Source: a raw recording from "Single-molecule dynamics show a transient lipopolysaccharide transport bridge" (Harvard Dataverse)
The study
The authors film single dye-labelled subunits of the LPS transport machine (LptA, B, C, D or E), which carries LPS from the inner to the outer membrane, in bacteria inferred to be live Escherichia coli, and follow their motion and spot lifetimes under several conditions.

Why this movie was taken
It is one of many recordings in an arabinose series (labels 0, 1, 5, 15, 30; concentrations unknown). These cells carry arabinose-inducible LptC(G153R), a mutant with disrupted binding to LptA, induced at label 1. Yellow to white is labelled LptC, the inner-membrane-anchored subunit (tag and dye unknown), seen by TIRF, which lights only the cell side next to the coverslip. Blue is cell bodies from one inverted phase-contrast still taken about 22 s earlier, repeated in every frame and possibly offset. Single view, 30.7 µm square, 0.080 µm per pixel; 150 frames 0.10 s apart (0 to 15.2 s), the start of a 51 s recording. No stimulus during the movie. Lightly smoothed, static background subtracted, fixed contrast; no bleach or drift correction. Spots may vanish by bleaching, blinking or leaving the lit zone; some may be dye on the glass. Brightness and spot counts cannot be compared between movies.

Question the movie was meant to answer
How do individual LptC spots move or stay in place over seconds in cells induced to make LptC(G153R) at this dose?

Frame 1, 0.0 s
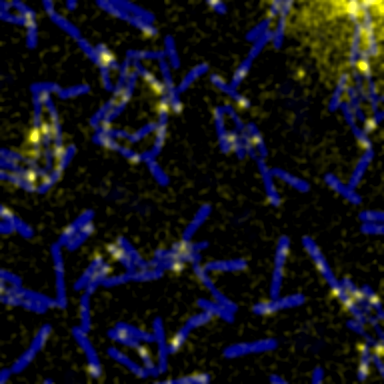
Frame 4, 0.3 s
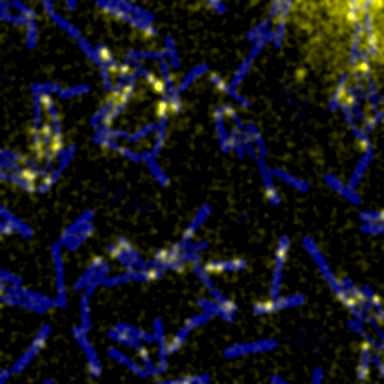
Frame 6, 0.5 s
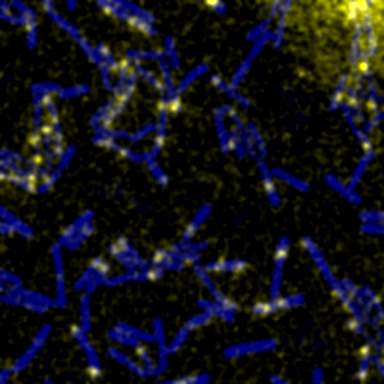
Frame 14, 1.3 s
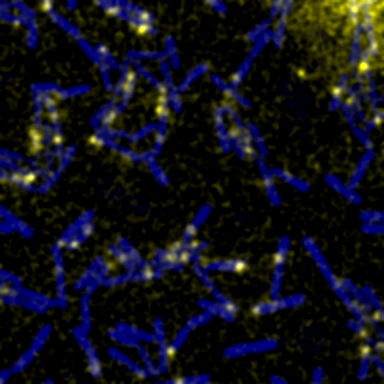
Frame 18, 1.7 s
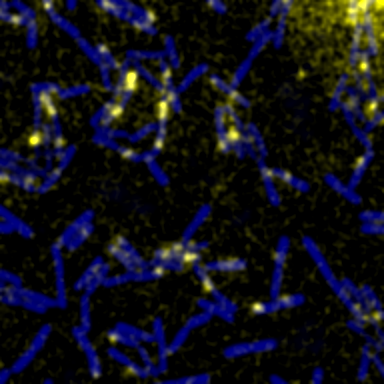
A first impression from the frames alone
LptC returns to one flank site for the whole movie. The contact sheets show compact LptC at nearly the same place at 0.0, 1.7, 2.1, 3.1, 3.5, 4.6-4.7, 6.9, 9.5, 11.2-11.4 and 13.9-15.2 s, roughly within 0.3 µm by eye. The site looks dim or empty in between, for example at 2.4, 5.2, 7.2, 9.1 and 10.8 s. The notes treat these as separate brief events. Repeated reoccupation of a site along a flank is harder to explain by polar geometry than the pole returns already noted. It could be a fixed acceptor, such as an immobile LptD/E-anchored bridge end that captures successive LptC molecules. It could also be one blinking held molecule, blinking dye on the glass beside the cell, or a hidden rod end or division site. It lies slightly outside the offset outline.

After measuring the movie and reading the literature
Recurring bright patch is probably a cell end
A patch on the edge of a bacterial cluster that keeps lighting up with the LptC protein is about one micrometre long and is probably the end of a cell, and a simulation without any capture site gives similar crowding in 20 of 125 runs, so one fixed capture point is not shown but not fully excluded.

What could not be tested comes first: there is no membrane or LptD label, the last 36 s of the recording were not available, and the source paper could not be opened. Whether LptC is held at one point by a bridge end is therefore not settled.

LptC is anchored in the inner membrane and should wander unless it joins a bridge to the outer membrane. The first reader saw it return to one place on a cell flank. The returns are real: the patch brightens and dims for 15 s, 14 of 16 quoted bright times hold, and there are no repeated frames and almost no drift.

The patch is wider than one site. Spots fill about 1 µm of the rod, and two are present at once in 17 of 108 frames. At the most crowded point, 25 of 125 spots lie within 0.12 µm; for dye on the glass it is 146 of 150. That argues against a single blinking molecule.

Its position looks like a cell end. In 5 of 5 time blocks the light stops sharply at one level, the rod above is nearly dark, and the phase image dips there. That it is a pole is inferred.

The recheck brought evidence against me. All 7 visits touch one point near the tip, and 5 of 6 holds fall close to it; I had written that holds were scattered, which was wrong. Single bright spots also show no clear increase of displacement with time, though they jitter several times more than the glass spot, so I no longer give a diffusion constant.

Is a capture site then needed? I simulated molecules diffusing without one in a capped rod, rendered and detected like the data. Crowding as strong as observed appeared in 20 of 125 runs, and as many clustered holds in 86 of 125. A curved end seen in projection piles up spots by itself. The settings were not fitted, so this shows that a site is not required, not that it is absent. The rod's upper part is also twice as bright as its lower part, more than uniform diffusion usually gives; tilt or mild retention could add to it.

Among 9 isolated rods the hottest stretch lay in the outer third in 8, but only 5 had an end clearly brighter than the middle, and the one in this movie had dimmer ends. So bright ends are not a rule here.

Re-brightening maxima occur in all four other movies opened, including one without arabinose, so nothing ties this to LptC(G153R). Mobile protein with a persistent polar signal is known for DcuS. I rate a cell end with moving LptC at about 68%, and a single fixed acceptor at about 8%.

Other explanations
1. Mild retention spread over the cell end: about 17%. For: crowding on the high side of the simulation (20 of 125 runs reach it), ratio of 2.0, holds mostly near the tip. Against: upper-to-lower ratio only 1.2 and 1.5 in the first two blocks; a neighbouring rod shows similar crowding; lit geometry unknown.
2. Fixed acceptor at one point, such as an LptD/E-anchored bridge end: about 8%. For: 7 of 7 visits and 5 of 6 holds near (32.7,131.6). Against: 100 of 125 spots elsewhere; clustered holds are as many in 86 of 125 site-free runs. Decisive tests not possible here: LptD co-label and the remaining 36 s.
3. One blinking fixed molecule or dye on the glass: about 2%. Against: spread several times that of the glass spots, two peaks at once, movement of up to about 1 µm.
4. Septum between chained cells, neighbouring-cell or out-of-focus light: about 5%. The sharp edge and phase dip also fit a septum.

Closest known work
PMC4280142 (opened at keyword passages) is the nearest I opened: DcuS, an E. coli inner-membrane sensor kinase, is enriched at the poles while its assemblies stay highly mobile and recover after bleaching (half-time 62 s). Same: mobile inner-membrane protein with a persistent signal at cell ends. Differs: another protein, true polar clusters, slower scale. Left as new: only that one probable LptC cell end does something similar over 15 s, which is slight.
PMC12498426 (opened at keyword passages): cites the source paper and calls the bridge's jelly-roll interactions transient; in vitro NMR, no imaging.
PMC13742822 (opened): LptB2FGC-LptH structures; keywords found no match.
PMC10842706 (source paper): could not be opened.
PMC8727689 (listing only, not opened): Lpt machine stability after depletion of components.

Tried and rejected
Withdrawn after the recheck: 'holds fall at different positions' (5 of 6 are near the tip) and D of about 0.1 µm²/s (single-peak MSD plateaus). Rejected: local registration value (2.1, 0.0) from dissimilar images; ring test for rod ends in touching cells; brightness steps, because the brightest spots clip; independent-draw null as decisive, because frames are correlated. The one-dimensional simulation ignores TIRF depth and tilt; the rendered one includes them but is not fitted. The isolated-rod test has only 9 rods and time-averaged brightness; one (ratio 7.2, third-listed dose-1 movie) may be dye beside a cell.

Could processing have made it? Projecting a curved membrane piles spots at a rod end, and the detection window, 7-px peak spacing, smoothing and 2x enlargement blur close molecules together; these can produce much of the apparent single site. Subtracting one static background can darken constant signal but would not create on-off visits. The 15 s excerpt may overstate recurrence; the spot-rich crop favours busy sites.

